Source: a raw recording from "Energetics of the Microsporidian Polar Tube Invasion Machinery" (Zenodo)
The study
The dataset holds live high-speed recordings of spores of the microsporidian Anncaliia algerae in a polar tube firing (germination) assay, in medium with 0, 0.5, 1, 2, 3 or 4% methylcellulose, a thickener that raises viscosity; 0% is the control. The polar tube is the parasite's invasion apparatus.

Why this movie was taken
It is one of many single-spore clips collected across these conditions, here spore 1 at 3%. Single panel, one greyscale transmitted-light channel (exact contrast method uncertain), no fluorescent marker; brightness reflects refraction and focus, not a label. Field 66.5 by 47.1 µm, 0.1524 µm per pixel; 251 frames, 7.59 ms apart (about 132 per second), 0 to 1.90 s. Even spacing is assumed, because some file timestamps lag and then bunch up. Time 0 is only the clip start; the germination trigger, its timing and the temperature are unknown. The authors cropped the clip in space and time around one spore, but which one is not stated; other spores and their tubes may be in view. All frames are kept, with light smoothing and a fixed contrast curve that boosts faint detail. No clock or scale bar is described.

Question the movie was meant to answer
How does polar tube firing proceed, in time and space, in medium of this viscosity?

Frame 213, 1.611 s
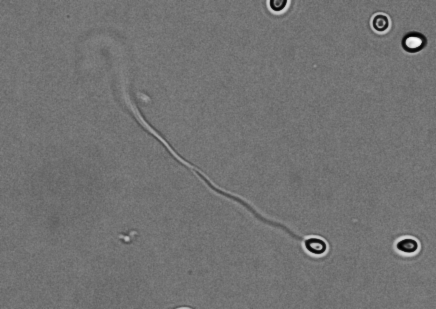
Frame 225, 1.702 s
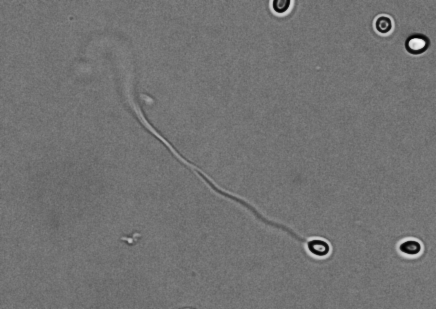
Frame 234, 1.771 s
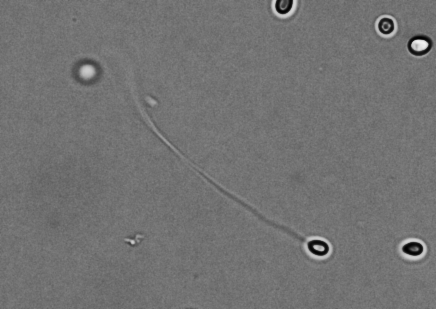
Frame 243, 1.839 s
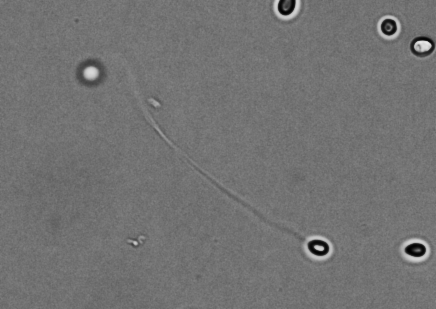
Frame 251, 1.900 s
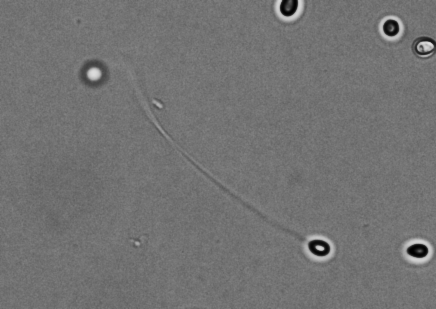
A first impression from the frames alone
The tube loses its waves while its two ends move closer together, so its contour probably contracts. Seen: the bends persist from extension to about 1.70 s, then largely disappear within roughly 70-100 ms as the droplet fills. The spore moves toward the tube relative to its unfired neighbour (gap about 14.0 to 15.1 µm), with a small component off the row, roughly along the tube axis. The spore-to-droplet distance also falls. Inference: unbending alone would push the ends apart. Waves vanishing while the ends converge needs a shorter contour, or tilt out of plane. Established: tube shortening after cargo emergence is known in microsporidia. Here it starts as the droplet fills, which could mean the tube wall was held extended by pressure or contents and recoiled elastically when these left.

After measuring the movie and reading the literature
Parasite's invasion tube straightens and shortens as it empties
In three of three microsporidian spores filmed while their cell contents burst from the far end of the wavy injection tube, the tube faded and the spore was pulled towards it; in the one clip sharp enough to measure, the tube itself became 1 to 2% shorter as its bends flattened.

Tests missing or weak come first. No clip has depth data, no pressure was measured, and the main clip's far tube is out of focus, so contour length was measured in only one of three discharging clips. The elastic cause is therefore inferred.

A microsporidian spore fires a hollow tube and pushes its cell contents (the sporoplasm) through it. In this 3% methylcellulose clip the tube stays wavy for over a second. As a bright droplet fills at its tip, the waves largely vanish and the spore is drawn towards the tube. The observation holds: the spore moves 1.0 µm along the tube base with at most 0.05 µm sideways, against a scatter of 0.04 µm before. The droplet moves the opposite way, and their distance falls 3.2%. Wave amplitude halves in about 90 ms as tube contrast falls.

Fading with spore movement towards the tube occurs in 3 of 3 clips with a bulk discharge. Wave loss is clear in two and weakly measured in the third. Two tubes that do not empty keep their waves. The 4% clip is unusable.

The 2% clip is decisive, because its tube is traceable and near focus. Its contour drops 1.0% in about 0.1 s and 1.8% by about 0.8 s. The shortening lies between two bends on the tube, while the stretch next to the spore does not shorten. That argues against withdrawal into the spore. Tilt is unlikely, needing several micrometres of height change, but fading is somewhat stronger near the spore and only 3D would exclude it.

In that clip one sporoplasm body is out well before; the tube straightens only when a second dense body appears. This would fit the source paper's two-stage cargo transport, but it is one clip. Against a single instant recoil: in the other 3% spore fading begins before movement, and shortening or spore movement continues after the waves level off.

The core is known. A. algerae tubes shorten 3% by 3 s after discharge, and E. hellem tubes 24%, spread along the tube (PMC7526891). Recoil of the wall after cargo passage is proposed in another species (PMC10931468). Searched passages of the source paper do not mention shortening. What remains new is the coupling in time of emptying, bend loss and pull on the spore. Frixione 1992 could not be opened and may already describe it.

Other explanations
1. Tilt out of plane. For: distal tubes in both 3% clips are defocused, so tilt may add to the main clip's 3.2%. Against: in the 2% clip pure tilt needs about 6 µm height over 41 µm (my estimate). Contrast there falls in all thirds (28.2/32.3/34.2 to 20.4/26.0/29.7), more proximally; this unevenness could be emptying order or slight focus change, so tilt is made unlikely but not excluded without 3D. About 6% as whole cause.
2. Fired spore sticks to glass while the rest drifts. For: its image position is nearly constant after frame 231 in the main clip. Against: droplet moves the opposite way; fired spores in the other two clips start moving towards the tube. About 2%.
3. Unbending without contraction. Would push the ends apart; they converge. Excluded by sign, unless tilt is large.
4. Waves lost only to defocus or low contrast. Repeats in the 2% clip where the tube stays sharp; cannot move a spore. Under 3%, but may add to the apparent loss in the 3% clips.
5. Tube withdrawn into the spore or spore buckling. Tested in the 2% clip and came out against: proximal segment does not shorten. Not tested in the 3% clips. About 4%.
6. Slow wall relaxation independent of cargo. Against: waves last over 1 s in the full 0% tube. May explain the slow tail. About 12%.

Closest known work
Nearest: PMC7526891 (opened, passages read; Jaroenlak 2020). Same: the tube shortens after cargo expulsion, A. algerae by 3% at 3 s and E. hellem by 24%, the latter spread along the tube rather than withdrawn into the spore. Differs: length at two time points; passages do not mention loss of waves, pulling of the spore or the instant of discharge. Left as new: the time-resolved coupling only.
PMC10931468 (opened, passages read; 2024, Vairimorpha necatrix). Same: shortening after cargo emergence; wall stretches for cargo and contracts afterwards; mechanical recoil discussed. Differs: species; static cryo-ET plus 15 frames/s video; no bend loss found.
Frixione et al. 1992, cited in PMC7526891 for shortening in A. algerae: not opened, not found by the searches; may describe straightening.
PMC10468886 (opened, passages read): review; rapid shortening once sporoplasm is released, elastic diameter.
PMC10942582 (opened, passages read): source paper; two-stage cargo, no shortening found.
PMC10381864 (opened, passages read): PTP1 described as having high tensile strength and elasticity.

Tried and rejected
Tests that could not be run, or stayed weak: 3D contour (no z data); main-clip contour (distal tube defocused); pressure or force; 4% control (trace unusable). My earlier 3% spore 2 tracking was seeded off-target and is replaced by template matching; its template score falls to 0.80 by frame 210, though the movement is large. First 3% spore 2 and 4% wave traces used misplaced chords and jumped; redone in a check. The particle tracker in a check slid onto the tube; a check replaced it. The a check centreline was unreliable after frame 238; a check replaced it. The 2% contour in a check had 1 px integer-sampling jumps; re-measured in a check. Just before discharge the 2% chord rises slightly (269.2 to 269.6 px, frames 272-280); unexplained.
Processing: light smoothing and the contrast curve cannot move spores; my 3- to 5-frame averaging blurs timing by up to about 40 ms, so the order of events within 0.1 s is not claimed. The clips were chosen and cropped by the authors, so 3 of 3 is not a population rate.

